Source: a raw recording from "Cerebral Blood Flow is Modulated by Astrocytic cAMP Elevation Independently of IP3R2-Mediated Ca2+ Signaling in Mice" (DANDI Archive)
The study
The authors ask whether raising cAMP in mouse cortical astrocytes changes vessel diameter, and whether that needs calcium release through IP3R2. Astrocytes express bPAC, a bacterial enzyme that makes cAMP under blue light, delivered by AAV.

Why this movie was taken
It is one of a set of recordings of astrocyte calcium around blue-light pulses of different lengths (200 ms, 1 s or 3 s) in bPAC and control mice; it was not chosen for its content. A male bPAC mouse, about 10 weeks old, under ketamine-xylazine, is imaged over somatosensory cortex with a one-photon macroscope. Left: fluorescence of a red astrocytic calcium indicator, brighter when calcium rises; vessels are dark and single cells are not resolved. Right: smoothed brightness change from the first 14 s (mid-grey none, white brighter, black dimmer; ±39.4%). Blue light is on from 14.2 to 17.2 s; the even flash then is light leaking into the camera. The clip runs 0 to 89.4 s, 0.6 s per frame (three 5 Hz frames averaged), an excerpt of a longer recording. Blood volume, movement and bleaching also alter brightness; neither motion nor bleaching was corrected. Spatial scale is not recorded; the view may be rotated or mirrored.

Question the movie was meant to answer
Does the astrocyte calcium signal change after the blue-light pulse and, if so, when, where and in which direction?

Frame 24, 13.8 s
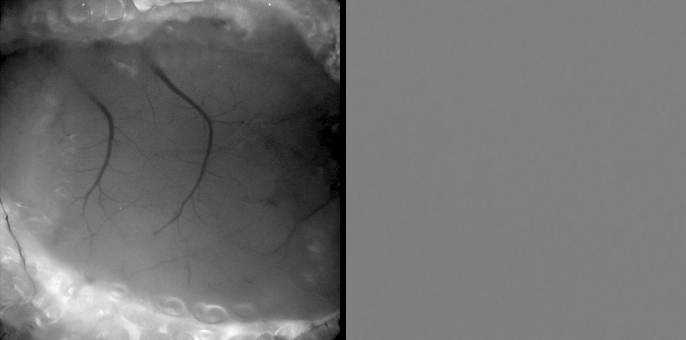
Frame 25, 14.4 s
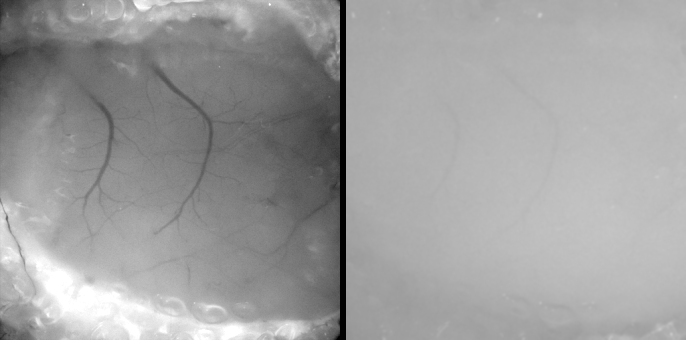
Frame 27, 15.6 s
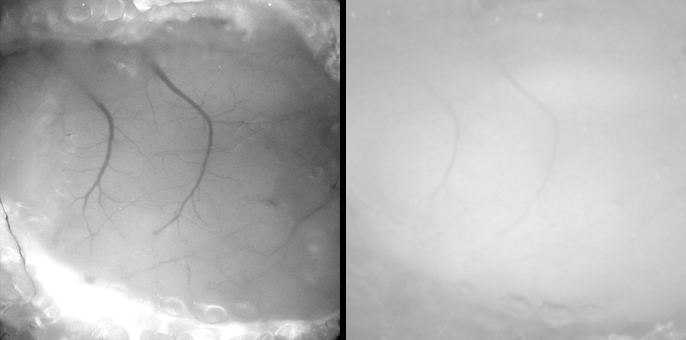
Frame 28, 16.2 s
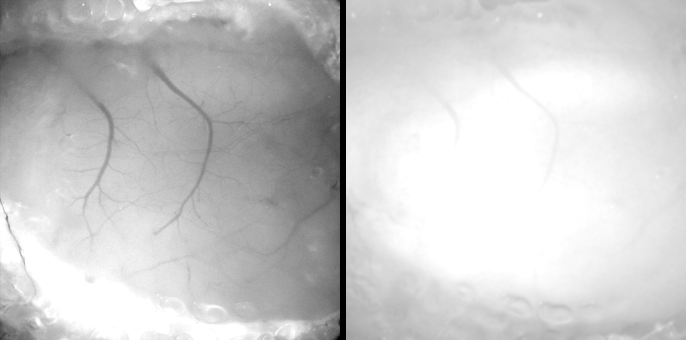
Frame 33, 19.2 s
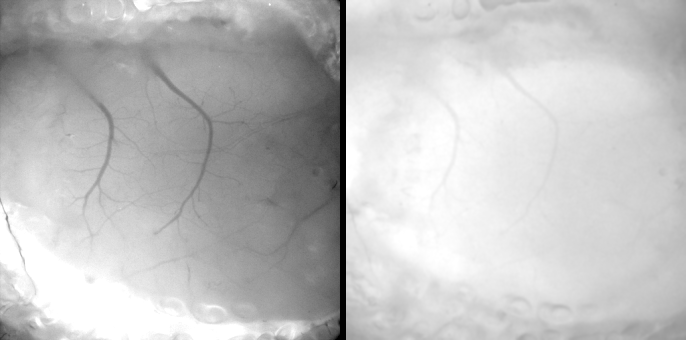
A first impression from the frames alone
Astrocyte calcium stays nearly flat for about a second of blue light, then rises steeply everywhere, as if cAMP had crossed a release threshold. Seen: brightness steps up evenly at 14.4 s (light leak), gains only 2-3% of baseline over central cortex by 15.0 s, then gains about a tenth by 15.6 s and drives most of central cortex to the map's ceiling by 16.2 s, with the light unchanged. No spreading front is visible at 0.6 s resolution. Notes on sister recordings say that 200 ms and 1 s pulses also give a rise about a second after light-on and a peak near 17-18.5 s. Inference: a short exposure may commit the cells to a self-amplifying release (for example calcium acting on IP3 receptors sensitised through PKA or Epac) instead of calcium tracking cAMP. A shared trigger, such as neuromodulator or neuronal release evoked by the first responding astrocytes, could also synchronise them. Simple delays in cAMP build-up and indicator response remain possible.

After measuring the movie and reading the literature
Astrocyte calcium rises after a second's delay
When blue light switches on cAMP production in mouse astrocytes, their calcium signal barely moves for roughly half a second to a second and then climbs across the cortex, even after a 0.2 s flash; slow enzyme kinetics and ordinary relay steps could explain this, and the recordings cannot tell whether a trigger threshold is also involved.

Blue light acting on bPAC in astrocytes is followed by a large calcium rise over the exposed cortex. Does its late, steep start show that cAMP crossed a release threshold? The tests that would decide, single-cell imaging, a cAMP sensor and pathway block, cannot be run on these movies.

The observation itself holds. Brightness steps by 17.9% as the light leak begins, gains 2.7% by 15.0 s and another 10.3% by 15.6 s. The difference panel then clips, but the fluorescence panel does not. With a fitted constant leak removed, the central cortex follows 0.6, 2.9, 12.1, 23.4, 30.7, 35.8 and 36.0%, running smoothly through light-off and peaking 3.3-3.9 s after light-on. No movement was measured.

A delayed rise occurs in 5 of 5 bPAC movies, from three mice, and in 0 of 1 control. In 1 of 5, 9996, the flat phase is weak. The centre leads the edges by about half a second, so the rise is not quite simultaneous.

The kinetics do not settle the mechanism. A smooth four-step cascade starting at light-on fits well, and beats a single abrupt onset in 4 of 5 movies. But a dead time of 0.46-0.73 s followed by two steps fits better still in 5 of 5, and simulated abrupt units with scattered onsets look like a cascade once averaged. Averaging over 0.6 s and many cells therefore removes the very feature in question. Late onset accompanies weak response inside the window only loosely, and depends on the model in the main movie.

More light did not give more calcium: over the same pixels, 3 s gave 33.2% against 58.7% for 1 s in one mouse, and 32.0% against 41.8% for 0.2 s in another. Lower baselines in the 3 s recordings confound this. It looks like commitment, yet bPAC may supply it: after a 50 ms flash in neurons its cAMP-gated current peaks at 1.2 s and halves in 10 s (PMC8522238). Against simple saturation, longer light gave larger cAMP responses in HeLa cells (PMC5544736). Equal kinetics in these astrocytes is inference.

The nearest opened precedent is PMC4169180: in cultured astrocytes a light-driven Gs receptor raises calcium through adenylyl cyclase and phospholipase C, largely by released ATP. What remains is in vivo timing and weak dependence on pulse length, which the source paper may already report; its text could not be opened.

I favour slow bPAC and relay kinetics at about 60%, with a threshold at about 20% and a transmitter trigger at about 15%. A 3 s control, unaveraged frames, randomised light power, single cells and P2Y1 block would decide.

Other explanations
1. Threshold or self-amplifying release (Epac/PKA-sensitised IP3 receptors), about 20%. For: a 0.2 s pulse gives a large response with t50 within about 0.2 s of the 3 s pulse (1.70 against 1.54 s); a dead time of 0.46-0.73 s improves the fit in 5 of 5 movies; 9996 favours abrupt onset. Against: long bPAC activity already explains short-pulse commitment, and a single synchronous onset fits worse in 4 of 5. Spread-out cell thresholds are not excluded.

2. Secondary transmitter trigger as the main cause of the delay, about 15%. For: in cultured astrocytes Gs-driven calcium needs adenylyl cyclase and PLC, and is strongly reduced by apyrase or a P2Y1 blocker (PMC4169180). It could equally be one of the relay steps. Against: no travelling front beyond a centre-to-edge gradient; untestable here.

3. Artefact, under 5%. Blue-light leak or red-indicator photoswitching should appear in the control and follow the light; the control returned to baseline within about 1 s. The control is one mouse at 1 s, and its indicator expression and light power are not recorded. More blood would darken the image; no movement was measured; bleaching has the wrong sign.

4. Indicator binding delay alone, under 5% (established knowledge: tens to hundreds of ms).

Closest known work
Nearest: PMC4169180 (passages opened). Gs-coupled optoB2AR raises calcium in cultured astrocytes; blocked by adenylyl cyclase and PLC inhibitors, reduced by apyrase and MRS 2179. Same: light-driven cAMP pathway gives astrocyte calcium. Differs: culture, receptor not bPAC, no latency in the passages read. Left as new relative to it: in vivo timing, and the weak dependence on pulse length (2 animals); the source paper may already hold both.

PMC8522238 (opened): bPAC 50 ms flash, cAMP-gated current peaks at 1.2 s, 10 s half-decay, in neurons. Supports short-pulse commitment. Longer pulses gave larger, longer currents with the PACmn variant, unlike here.

PMC4298566 (opened): bPAC in sperm; 200 ms gives a response lasting over 10 s; longer light, faster onset and larger response; section heading says calcium is unaffected. Differs in cell type and graded dose.

PMC5544736 (opened): bPAC and Pink Flamindo in HeLa; cAMP size and duration follow light duration, against saturation.

PMC6981284 (opened): during noradrenergic fibre stimulation in vivo, astrocyte calcium peaks before cAMP; different drive.

PMC10487464 (opened): Opto-Gq raises cortical astrocyte calcium in vivo; Gq route.

PMC12554215 (opened): DdPAC in cortical astrocytes; LTP persists without IP3R2; no PAC-evoked calcium time course in the passages read.

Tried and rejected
- My first reading, that the smooth cascade argues against a threshold: withdrawn. Dead time plus two steps fits better in 5 of 5, and spread-out abrupt units mimic a cascade.
- The simulation in a check separated abrupt from cascade only for synchronous onsets with rise constants 0.5-2 s; at 0.2 s the cascade mimicked it.
- Latency grading with local amplitude: negative in 5 of 5 by either model, but weak in main (rho -0.11 to -0.28) and 044 (-0.17 to -0.33), stronger; not used as evidence against a threshold.
- Right panel for kinetics: clipped in frames 28-29.
- Frame 29 as peak: leak plus signal.
- One-step rise without delay: rms 2.3-5.7%.
- Half-time maps in a check used approximate leak handling; fitted maps preferred.
- Dose-response: one pulse per length per animal, falling baselines, unknown randomisation.
- A check crashed and was repeated as a check.

